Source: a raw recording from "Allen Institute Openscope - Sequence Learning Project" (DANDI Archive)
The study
Head-fixed mice on a wheel passively watch three 2 s greyscale natural movie clips (A, B, C) while two-photon imaging covers four visual areas at two depths each. Random-order sessions come before and after training on A-B-C, to ask whether cortical neurons come to predict a learned sequence.

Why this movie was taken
One recording of many, not chosen for its content; a random-order session with no earlier training on record, 9 min in. Awake male mouse 683238, 99 days, Cux2-CreERT2;Camk2a-tTA;Ai93; GCaMP6f in upper-layer excitatory neurons brightens when a cell fires. Lateromedial visual cortex (LM), 277 µm deep. Left: fluorescence; right: same field as dF/F against each pixel's clip median, black 0% to white +92%. Pixels 1.17 µm; 142 frames, about 0.42 s apart, 0-59.32 s. Onsets (s): A 0.7, 6.7, 8.7, 30.8, 36.8, 40.8, 48.8, 50.8; B 14.8, 18.8, 20.8, 46.8, 52.8, 54.8, 56.8; C 2.7, 10.7, 16.8, 22.8, 34.8, 42.8, 58.8; grey -1.3, 4.7, 12.8, 24.8, 26.8, 28.8, 32.8, 38.8, 44.8. Mean running 4-7 cm/s at 0-6 s, 5 at 24-27 s, 1-4 from 54 s, otherwise about 0. Four raw frames averaged per frame, motion-corrected, smoothed; flickering speckle is noise; constant activity is hidden in dF/F.

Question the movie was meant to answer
Which cells brighten, when, and is there any relation to clips, grey screen or running?

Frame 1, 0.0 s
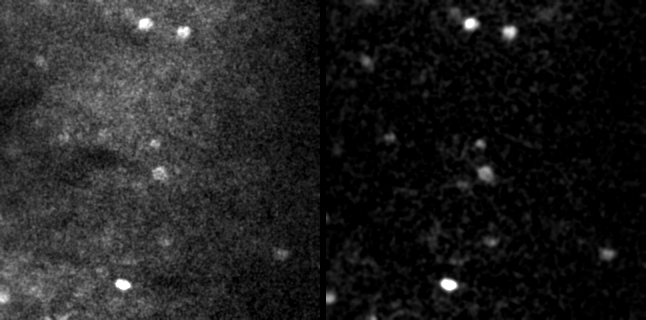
These are excitatory neurons of the lateromedial area, a higher visual area that receives strong input from primary visual cortex. At 277 µm the plane probably lies in deep layer 2/3 or near layer 4. When a neuron fires, calcium enters through voltage-gated channels and binds GCaMP6f, so the soma brightens within a fraction of a second and dims over roughly a second as calcium is cleared. Single spikes may go unseen, and bursts show best. In other work, such neurons respond sparsely to particular movie features, and running can raise their gain. The experiment asks whether they come to predict a trained A-B-C order; here order is random and no training is on record, so this is a baseline.

The population is sparsely active now, with the mouse running and the screen grey for 1.3 s. One soma near the lower edge and a pair near the upper edge stand far above their own medians in dF/F, while a mid-field cell, its small neighbour and a few others are moderately raised. Most of the tissue stays near baseline, and the dark patches are probably vessels. Because clip A starts only at 0.7 s, it cannot have driven this activity. Running, the grey screen, calcium left from the preceding stimulus or spontaneous firing remain possible.

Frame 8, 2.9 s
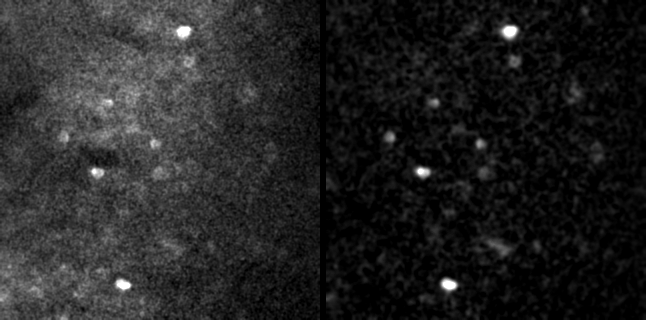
Different neurons take over the activity one after another while clip A plays, rather than the somata firing together. One of the upper pair fades by 1.7 s, and the mid-field cell peaks at 0.4 s, before the clip, then declines, as expected when firing falls and calcium is cleared. Its partner in the upper pair dips at 0.8 s and recovers strongly by 1.3 s, so it has probably fired again. The lower-edge soma stays bright throughout, suggesting sustained firing.

During A, a soma below the mid-field cell appears at 1.3 s, peaks at 1.7 s and fades, while one at the top edge flashes at 2.1 s and one in the upper field peaks near 2.5 s. Such staggered onsets would fit cells tuned to different moments of the movie, but one presentation cannot separate this from spontaneous firing. A cell beside the dark, probably vascular patch is already rising at 2.5 s and is bright at 2.9 s, so C, starting at 2.7 s, probably did not initiate that rise.

Beneath these somata, the diffuse tissue signal rises by about 7% as A begins, sinks, and rises again as C begins. This probably reports many weakly driven dendrites and axons. Running continues throughout, so it cannot by itself explain the turnover.

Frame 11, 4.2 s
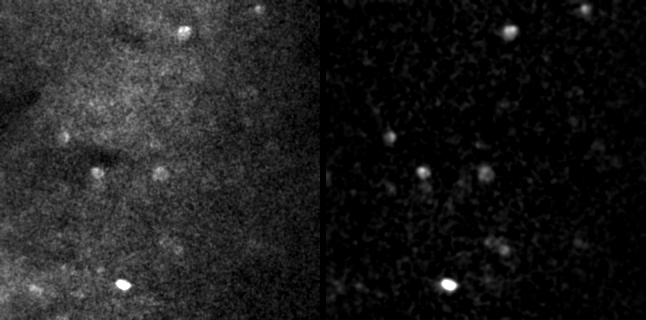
While clip C plays, the active set keeps turning over. The soma near the top edge that flashed late in A, to one side of the bright upper cell, is faint again by 3.4 s and clearly raised at 3.8 s, about 1.1 s after C began, then dims slightly. It has therefore fired in both clips. The larger mid-field soma, weakened since its first peak, rebounds between 2.9 and 3.4 s, holds to 3.8 s and eases by 4.2 s, which suggests a new burst early in C. Its ring shape fits GCaMP6f filling the cytoplasm but sparing the nucleus.

Other cells are falling silent. The bright upper cell and the one beside the dark patch hold until about 3.4 s and then decline, while several weaker somata nearly vanish, as expected when calcium is cleared without new bursts. The lower-edge soma remains bright across grey, A and C, so its firing is not specific to one clip; running or persistent spontaneous drive could sustain it.

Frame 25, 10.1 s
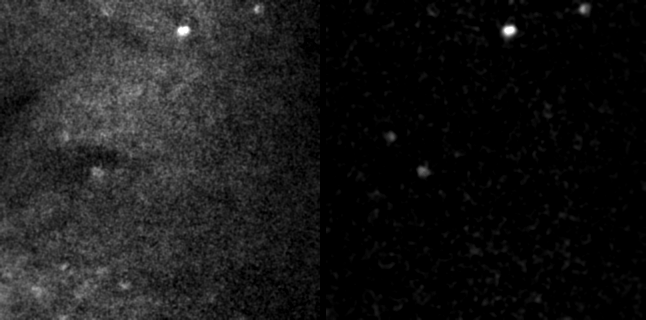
The strongest firing passes from the lower-edge soma to the bright upper cell. The lower soma stays bright through grey and most of A, is weaker by 8.0 s and is near baseline at 9.3 s, so its calcium is clearing after firing fell. Running ended around 6 s, so lost running-related drive is plausible, but it kept firing for over a second afterwards and one coincidence cannot show it.

The upper cell fades in grey and is only faintly and briefly raised during the first A. It is at full strength 0.1 s into the immediate A repeat and stays there. Each frame averages about 0.4 s, so this burst could be an onset response or could have begun just before the switch; if A drives the cell, it does so unreliably. The top-edge soma reappears 1.3 s into the first A and 1.4 s into the second, matching its flash 1.4 s into the A at 0.7 s. That hints at a feature late in A, although it also fired in C.

The large mid-field soma declines after C ends, while its small neighbour peaks during grey. The soma below the dark patch fires across grey and both A clips, dimming only at 10.1 s, so stopping running did not silence the population.

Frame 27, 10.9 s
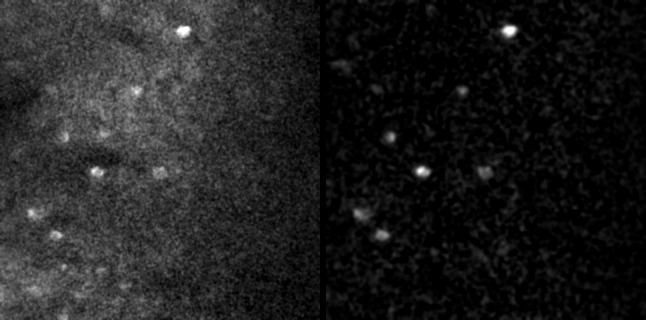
The active group widens around the switch from A to C while the mouse is still, so this recruitment does not need running. A lower-field soma and the larger ring-shaped mid-field soma are already raised at 10.5 s, late in A and just before C starts at 10.7 s. C onset therefore probably did not start their firing, although it may sustain it. The mid-field soma, the same cell that rebounded around the earlier A-to-C switch, may be responding to a late feature of A, or to both clips.

The soma below the dark patch changes little until 10.5 s and then brightens sharply by 10.9 s, so new spikes have probably reversed its dimming. A left-hand neighbour of the lower-field soma, only a trace at 10.5 s, also becomes clear at 10.9 s. Because each frame averages about 0.4 s, this could be an early response to C, but late A or spontaneous firing remains possible.

The top-edge soma fades as its calcium clears, while the bright upper cell stays strong across the switch.

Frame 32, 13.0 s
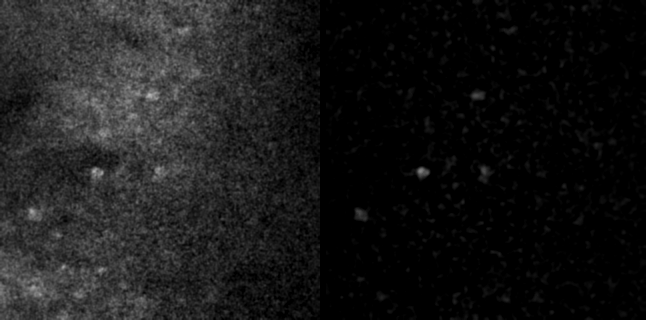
The active group shrinks during C, mostly before grey returns at 12.8 s, so grey onset cannot have started the decline. The ring-shaped mid-field soma jumps to its peak at 11.4 s, 0.7 s into C, then dims as calcium is cleared, which suggests a burst. In the first C it also peaked 0.7-1.1 s after onset, so C may contribute, although this time its rise began late in A.

The bright upper cell loses its signal by about 12.2 s, having also declined partway through the first C; C may not sustain its firing. Brief responses appear in a soma below it at 11.4 s and in the top-edge soma at 11.8 s. The latter is the cell that responded 1.1 s into the first C, now at the same delay. Since it also fired 1.3-1.4 s into all three A clips, it may follow something common to both movies.

The left-hand soma that appeared at the switch climbs and then holds until 12.6 s, while the lower-field soma beside it fades early. The soma below the dark patch rebounds at 12.6 s, probably with new spikes, as another upper-field soma appears. Without running, turnover continues.

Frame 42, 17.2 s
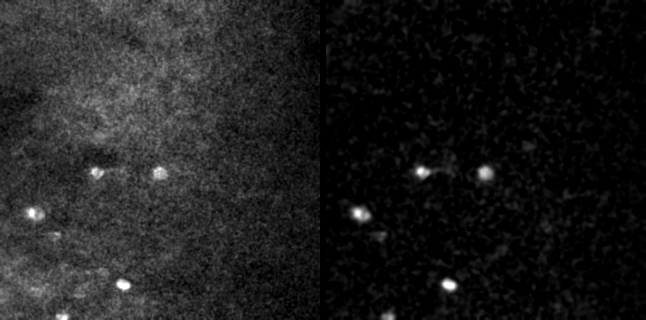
The population falls almost silent in grey and is then recruited again during B, with the mouse still. The four somata active at 13.0 s are near baseline by 13.5-13.9 s, as expected if firing stopped and calcium cleared. The diffuse tissue signal drops with them, to about 14% below its median 0.7 s into grey, so shared drive has probably fallen as the movie ended. Grey does not abolish firing, though: one lower-field soma brightens at 13.9-14.3 s and fades by 15.1 s.

The lower-edge soma, the one that led at the start, is faint 0.3 s into B, intensely bright at 0.8 s and only slightly dimmer at 17.2 s, which suggests continued spiking. The ring-shaped mid-field soma jumps up between 16.0 and 16.4 s, late in B, so its rise late in A was not specific to A. A soma at the extreme left edge flashes at the same moment, 1.6 s into B, and is lost within one frame; a bottom-edge soma peaks by 16.8 s.

The soma below the dark patch becomes bright by 0.4 s into C. The left-hand soma was faint late in B and had subsided at the switch, then jumped within 0.4 s of C onset. Both cells repeat their rise around the last switch to C.

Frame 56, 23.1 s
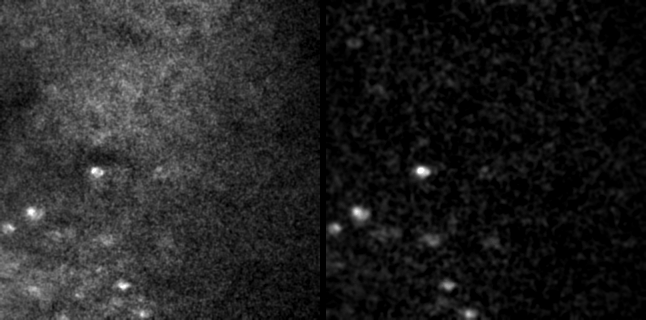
With the mouse still, some neurons now follow the clips repeatably while others ignore them. The best candidate for B is the soma at the extreme left edge: silent 0.6 s into the first of these two B clips, bright at 1.4 s, dimmer at the switch, then bright again 1.5 s into the repeat. With its flash 1.6 s into the earlier B, three similar delays in three clips suggest a late feature of B.

The larger mid-field soma clears its calcium during C, returns late in the first B and is brightest at 20.6 s, 1.8 s into the clip, echoing its late rise in the earlier B. It is weak late in the second B, so any response is unreliable. The lower-edge soma fades through the first B but bursts again 1.1 s into the second.

The left-hand soma stays bright through C, brightens again 0.6 s into the first B, then fades until late in the second. It returns around the switch to C and is bright 0.3 s in, its third rise around a C onset, although the new burst in B shows it is not C-specific. The soma below the dark patch fires throughout, weakening the earlier hint that C drives it.

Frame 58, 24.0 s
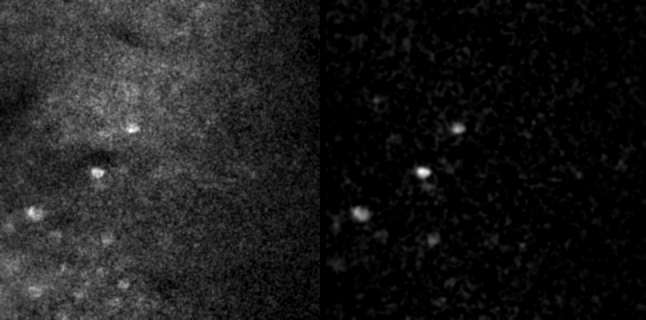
Early in C, with the mouse still, the neurons carried over from B fall silent while two cells stay active. The extreme-edge soma, the candidate for a late feature of B, dims by 23.6 s and is almost gone at 24.0 s. That fits firing that ended around the switch, with calcium then cleared. The lower-edge soma likewise fades over about a second, so C does not sustain it. A bottom-edge soma that flashed 0.3 s into C is nearly lost by 23.6 s, and another, farther below the dark patch, peaks then and dims.

The soma below the dark patch stays bright, and the left-hand soma dims only modestly 1.2 s into C. Because that cell also stayed bright through the preceding two C clips, a response extending into C now looks more likely than a brief response to the switch.

A soma above the dark patch is faint at 23.6 s but clear at 24.0 s, suggesting a fresh burst about 1 s into C. It could follow a feature of C or be spontaneous.

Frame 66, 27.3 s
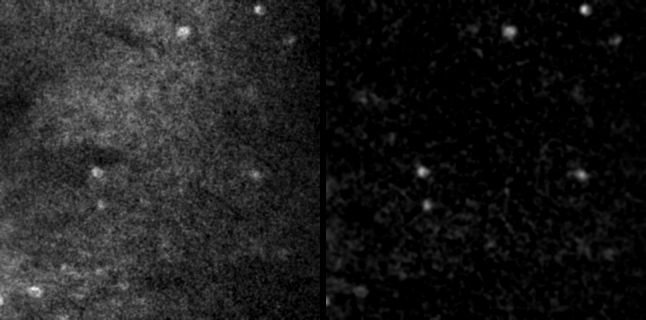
As grey replaces C and the mouse runs again, neurons fire in succession instead of the population falling nearly silent, as it did in the grey at 12.8 s when the mouse was still. That contrast fits running or arousal raising excitability, but a response to C ending and spontaneous firing remain possible.

The C-associated cells are already clearing calcium at 24.4 s, before the clip ends: the soma above the dark patch fades and the left-hand soma dims, then is lost by 25.2 s. By then a soma near the upper right edge and one at lower left are bright. The lower-edge soma follows at 25.7-26.5 s, and at 26.5-26.9 s the bright upper cell fires strongly, nearly 2 s into unchanged grey, so clip onset cannot explain it.

The soma below the dark patch stays bright into grey, then dims by 27.3 s despite the recent running. Running therefore does not drive all cells alike.

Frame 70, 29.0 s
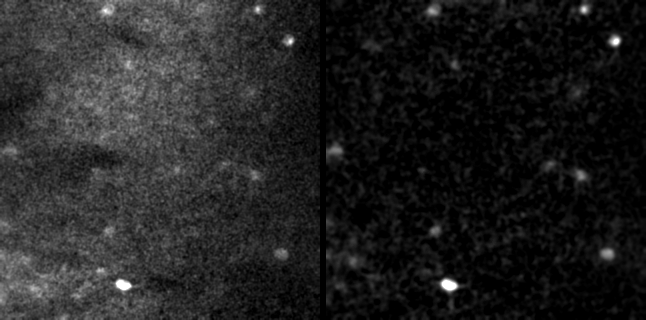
Neurons keep joining after running stops at about 27 s, although the screen has been grey since 24.8 s. This recruitment therefore needs neither a clip nor ongoing running. Arousal outlasting the run or spontaneous network activity could explain it, and it weakens the idea that grey without running silences the population.

One soma, farther below the dark patch, rises at 27.8 s, peaks at 28.2 s and is weak by 29.0 s, as expected for a short burst followed by calcium clearance. The lower-edge soma, quiet since 26.5 s, goes from faint at 28.6 s to the strongest signal in the field at 29.0 s, so a strong burst probably began before the nominal grey-to-grey boundary at 28.8 s. Two right-hand cells are also raised at 28.6 s; the upper one strengthens while the lower one dims.

The soma below the dark patch and the bright upper cell lose nearly all their signal by 28.2 s. Others, near the top edge and mid-right, stay active throughout, so the turnover is cell-specific.

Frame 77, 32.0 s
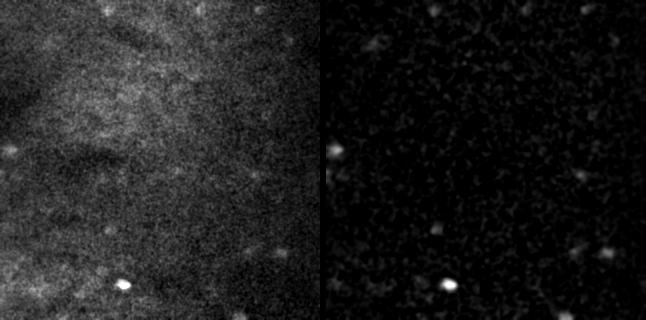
Activity narrows as clip A replaces grey, with the mouse still, so this clip does not recruit the population broadly. Several neurons peak during grey: a lower-left soma bursts by 29.4 s and is weak by 30.3 s, while a top-edge soma peaks at 29.4-29.9 s and then clears its calcium. The upper right soma fires on until about 31.1 s and is almost silent by 32.0 s.

Two cells brighten around A onset. The soma farther below the dark patch, after its earlier burst in grey, is rising at 30.7 s, as A is about to begin, and peaks at 31.1 s, so A may not have started it. A second top-edge soma is faint at 30.7 s and bright 0.3 s into A, a better fit to an onset response; both then fade. A bottom-edge soma, quiet at 31.1 s, is bright by 32.0 s, perhaps following a later feature.

The lower-edge soma stays intense for 3 s with little decline, so continued spiking is likely. A soma at the left edge, well above the B candidate and a different cell, persists across grey and A.

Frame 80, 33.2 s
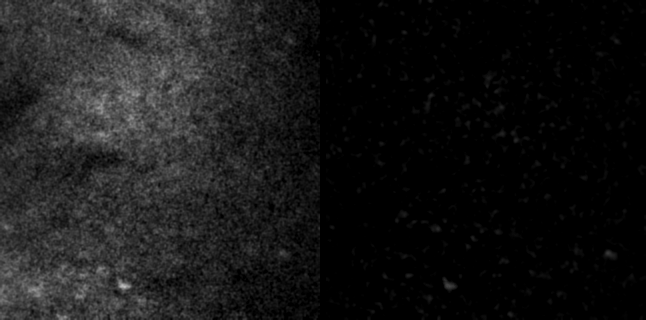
The population falls almost silent, and the decline begins during the last part of A, so grey onset at 32.8 s cannot have started it. By 32.4 s the left-edge soma, the bottom-edge soma and the one farther below the dark patch have all dimmed, and by 32.8 s they are faint or lost. The bottom-edge response was therefore short. The lower-edge soma dims step by step from its intense peak to a faint remnant at 33.2 s, halving in under a second, as expected if its long firing stopped and calcium was then cleared.

Only the lower-right pair holds on: one cell rebounds slightly at 32.8 s but is lost by 33.2 s, while its neighbour stays faintly raised.

The diffuse tissue signal also drops to about 11% below its median at 33.2 s, 0.4 s into grey, much as it did at 13.5 s. Losing somata and diffuse signal together suggests a shared fall in excitatory drive, first late in A and then as the movie ends. Fine tissue texture is unchanged, which argues against a focal shift. The active grey at 27-29 s shows that neither grey nor stillness guarantees silence.

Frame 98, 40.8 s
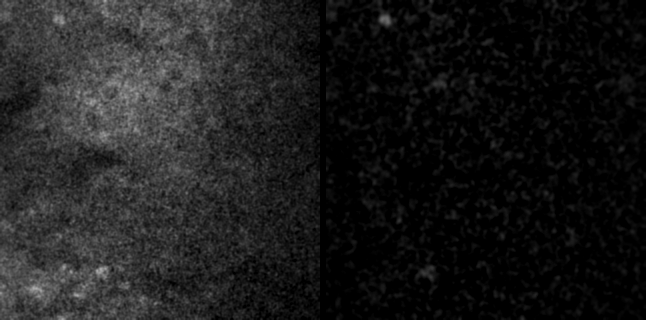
The near-silence at 33.2 s is brief: by 34.5 s, still in grey with the mouse still, the soma farther below the dark patch fires again, with an upper-right and a lower-right cell. Spontaneous network activity could explain this; no clip or running does.

One second into C, the first has cleared its calcium, while the other two stay bright, so C did not start their firing. A right-hand soma between them grows during C and fades after A begins. The left-hand soma that rose around earlier C clips is faint 1.0 s into C, strongest at 1.4 s and already dimming when A starts, so it has now fired in four of five C clips.

The bottom-edge soma is weakly raised late in C and jumps to a strong peak 0.6 s into A, then fades by 38.3 s. It also fired 1.2 s into the A at 30.8 s, which makes it a candidate for A.

The field is otherwise silent late in A, as the diffuse signal dips again. In grey, the left-hand soma bursts at 39.1 s, so it is not strictly clip-tuned. A top-edge soma is bright at 40.8 s, around the onset of the next A, too close to tell which came first.

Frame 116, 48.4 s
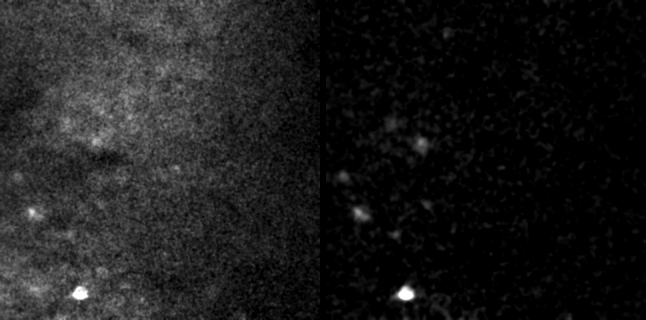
The population stays sparse through A, C and grey, then a larger group fires during B, all with the mouse still, so running is not needed. In A, a soma in the top corner bursts 0.4 s after onset, and the bottom-edge soma climbs to a peak 1.3 s in and has cleared its calcium 0.5 s into C. The bottom-edge cell has now fired in three consecutive A clips, at delays of 0.6-1.3 s, and stays quiet in this B, so A probably drives it, though not at one fixed moment.

A second lower-edge soma, some 50 µm from the one that fired in the first B, is absent 1.5 s into grey and already clear around B onset at 46.7 s. It is far brighter by 1.6 s, so spiking has probably continued; B may sustain it, but its start coincides with or just precedes the clip.

By late B, a left-edge soma, a brighter neighbour below it and a soma above the dark patch have joined. The neighbour is the left-hand soma that favoured C. The left-edge soma is not the earlier candidate at the extreme edge, which misses this B, so that cell's late-B response is not invariable.

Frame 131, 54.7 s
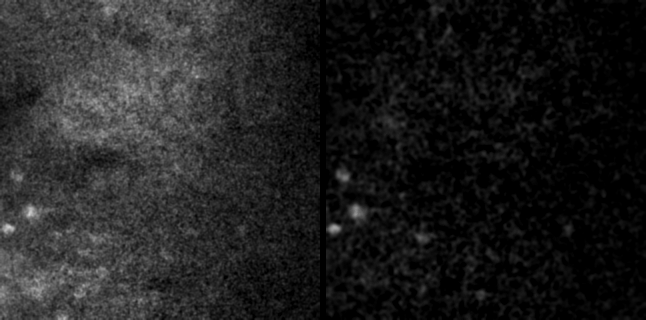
The strongest firing shifts from the B group to the bright upper cell during A, then returns to the left-hand cells when B comes back. The upper cell peaks 0.8 s into the first A, dims, peaks again 0.9 s into the repeat and is faint by its end. That suggests two bursts tied to early A, as in the repeat at 8.7 s, but it was silent or nearly so in the A clips at 30.8, 36.8 and 40.8 s. The bottom-edge soma also fires in both A clips, making five in a row, which is the most consistent clip response so far.

The left-edge soma and its neighbour are lost by 50.5 s and stay quiet through the second A. In B, the neighbour bursts strongly by 0.6 s, before the slow running recorded from 54 s, and the left-edge soma is clear by 1.5 s, much as in the previous B. The extreme-edge soma, the earlier late-B candidate, fires late in the first A and again 1.5 s into B, so it favours late B but is not clip-specific.

The second lower-edge soma clears its calcium during A, with a brief rebound, and does not return in B, weakening its link to B.

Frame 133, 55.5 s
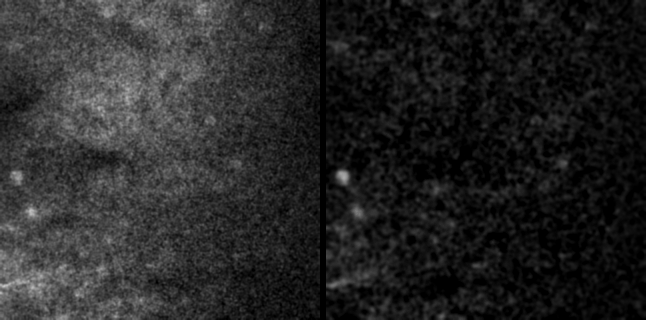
As B repeats and the mouse runs slowly, the whole tissue brightens while the left-hand group splits. The diffuse signal climbs to about 17% above its median by 55.5 s, its highest in the minute so far. Arousal with running, the clip and a small focal change could all contribute, because other dim structures lift with it.

The left-edge soma dims 0.3 s into the clip, then becomes the strongest signal by 0.7 s, well above the tissue around it, so it has probably fired a new burst. In the two B clips before, it rose only from 1.1-1.2 s onward, so this earlier rise weakens a link to one fixed late feature of B. Running could have added drive.

Its neighbour stays bright into the repeat and then dims, as expected when firing falls and calcium is cleared. The extreme-edge soma is fading by 0.3 s, so B onset does not sustain it.

A thin process, probably a dendrite or axon, appears at the lower left by 55.5 s. It may be active, or may have moved slightly into focus as the mouse ran.

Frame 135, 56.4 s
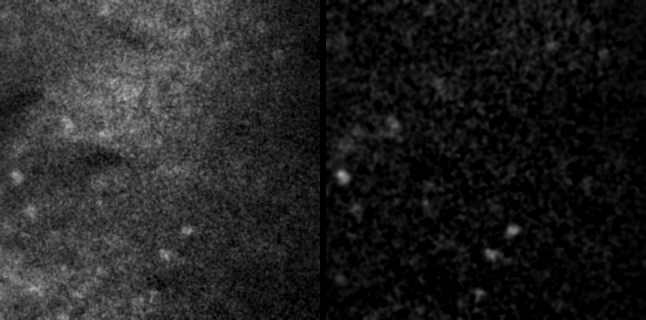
The left-edge soma keeps firing as B repeats, and other neurons join in turn while the mouse runs slowly. It brightens further to a peak at 56.0 s, 1.2 s into the clip, then dims, so new spikes probably added calcium until then. That peak lies nearer its late responses in the two B clips before than its early rise suggested, keeping a B link possible. Its neighbour fades steadily as calcium clears.

The diffuse brightening holds to 56.0 s and is falling by 56.4 s, so the shared drive or focal change behind it is brief. A mid-right pair and an upper-right soma are raised at 56.0 s and weak or lost by 56.4 s, and may only ride on it. By then, against the falling background, two lower-field somata have jumped from near baseline and a cell above the dark patch has appeared, 1.6 s into B, which could reflect a later feature of the clip or spontaneous bursts.

The thin process vanishes by 56.0 s, faster than calcium usually clears, supporting a brief focal shift; similar movement could contribute to one-frame responses.

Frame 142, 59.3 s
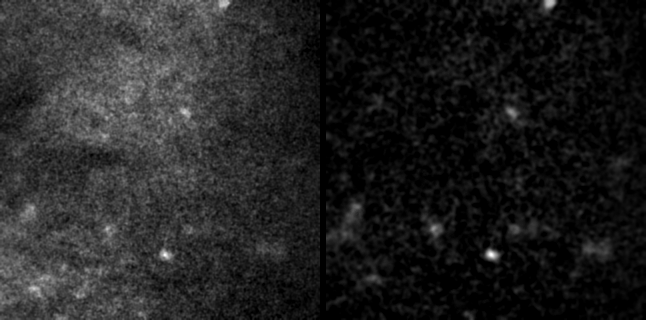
Two lower-field neurons now appear locked to late B. Both were raised 1.6 s into the previous B, fade by 0.8 s into this repeat as calcium clears, return by 1.3 s and are bright at 1.7 s. Similar timing in two consecutive clips fits a late feature of B, but neither fired clearly in the five B clips before, so slow running or arousal may be needed, and small focal shifts could contribute. The lower cell peaks around C onset, so its burst almost certainly started in B; its partner is already dimming.

The left-edge soma weakens early in this repeat, fires again at 57.6 s, 0.8 s into B, and then fades instead of staying bright to the end. It has now fired in four consecutive B clips, but at shifting delays. Its neighbour stays weakly raised into C.

A lower-edge soma flashes at 58.1 s and is nearly gone by 58.5 s. A top-edge soma rises across the switch, too early for C to have started it. A mid-field soma and the one farther below the dark patch appear 0.5 s into C and could be responding to it, but the clip ends before that can be tested.

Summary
These upper-layer excitatory neurons report firing as calcium binds GCaMP6f; brightness then falls as calcium is cleared. Throughout the minute, a small, changing set of LM neurons was active. At 0 s, in grey with running, a lower-edge soma and an upper pair led. The lower soma stayed bright through grey, A and C, then faded by 9.3 s, after running ended, and fired again in B, C and grey (15-33 s). With the mouse still, some cells fired during A, C and B (10-23 s), but the population became nearly silent around 13.5-13.9 s. Cells fired through grey at 25-30 s, during and after a run. A near-silence at 33.2 s had ended by 34.5 s, and activity then stayed sparse. Around the B onset at 46.8 s a second lower-edge soma became intense, joined by left-hand cells. From 54 s, with slow running, the whole tissue brightened (55-56 s), and left-hand, then lower-field cells fired in B repeats. This resembles sparse, cell-specific visual and spontaneous activity, with no evidence of sequence prediction.

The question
Partly. Averaged over presentations, the diffuse signal between somata rose about 2-5% within a second of clip onset and fell about 4-5% just after grey onset and late in A. This is probably neuropil, which in V1 responds more reliably than nearby somata (PMC5519560), though stray screen light is not excluded.

Among somata, the most consistent was a bottom-edge cell that fired 0.4-1.3 s into each of the last five A clips (30.8-52.8 s), barely in the first three. For B there are two different left-side cells: an extreme-edge soma, active 1.4-1.6 s into four of seven B clips (16.4, 20.2, 22.3, 54.3 s) but also late in one A, and a left-edge soma above it, active in the last four, at varying delays. Two lower-field somata fired late only in the last two B clips. A left-hand soma favoured C and B over A, but also fired in grey. The bright upper cell fired in some early A clips, missed others and fired in grey at 0 and 26.5 s. The soma below the dark patch fired across clips and grey to 27 s, so it is not clip-specific.

Grey could be quiet (33.2 s) or active (27-29 s). Running accompanied some activity, but many cells fired without it. Few repeats, many cells compared and 0.4 s averaging prevent firm tuning claims.

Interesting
1. Near-silences around 13.5 and 33.2 s followed declines that began before grey, and coincided with 11-14% dips in the diffuse signal; a similar dip came late in A at 38.3 s. Withdrawal of movie drive, perhaps with lower arousal, could explain them. I am fairly sure of the quiet, and moderately sure it partly follows the screen. Fine tissue texture did not change, so focus is an unlikely cause. Many repeats with pupil size, and a blanked objective to measure stray light, would test it.

2. The lower-edge soma held a nearly flat plateau until 7.6 s and again for about 3 s from 29.0 s, yet both times its signal halved in about a second or less once it fell. Slow clearance alone would not give that shape, so sustained spiking is more likely, although dye saturation could flatten the peak. Simultaneous cell-attached recording and imaging would test it.

3. Two lower-field somata brightened together late in consecutive B clips (56.4 and 58.5-58.9 s), but not in the five B clips before slow running began. They could share input that running or arousal gates, or belong to an ensemble; focal shifts are an alternative. My confidence is low. Noise correlations over many B repeats, with and without running, would test it; holographic stimulation of one cell could probe coupling.

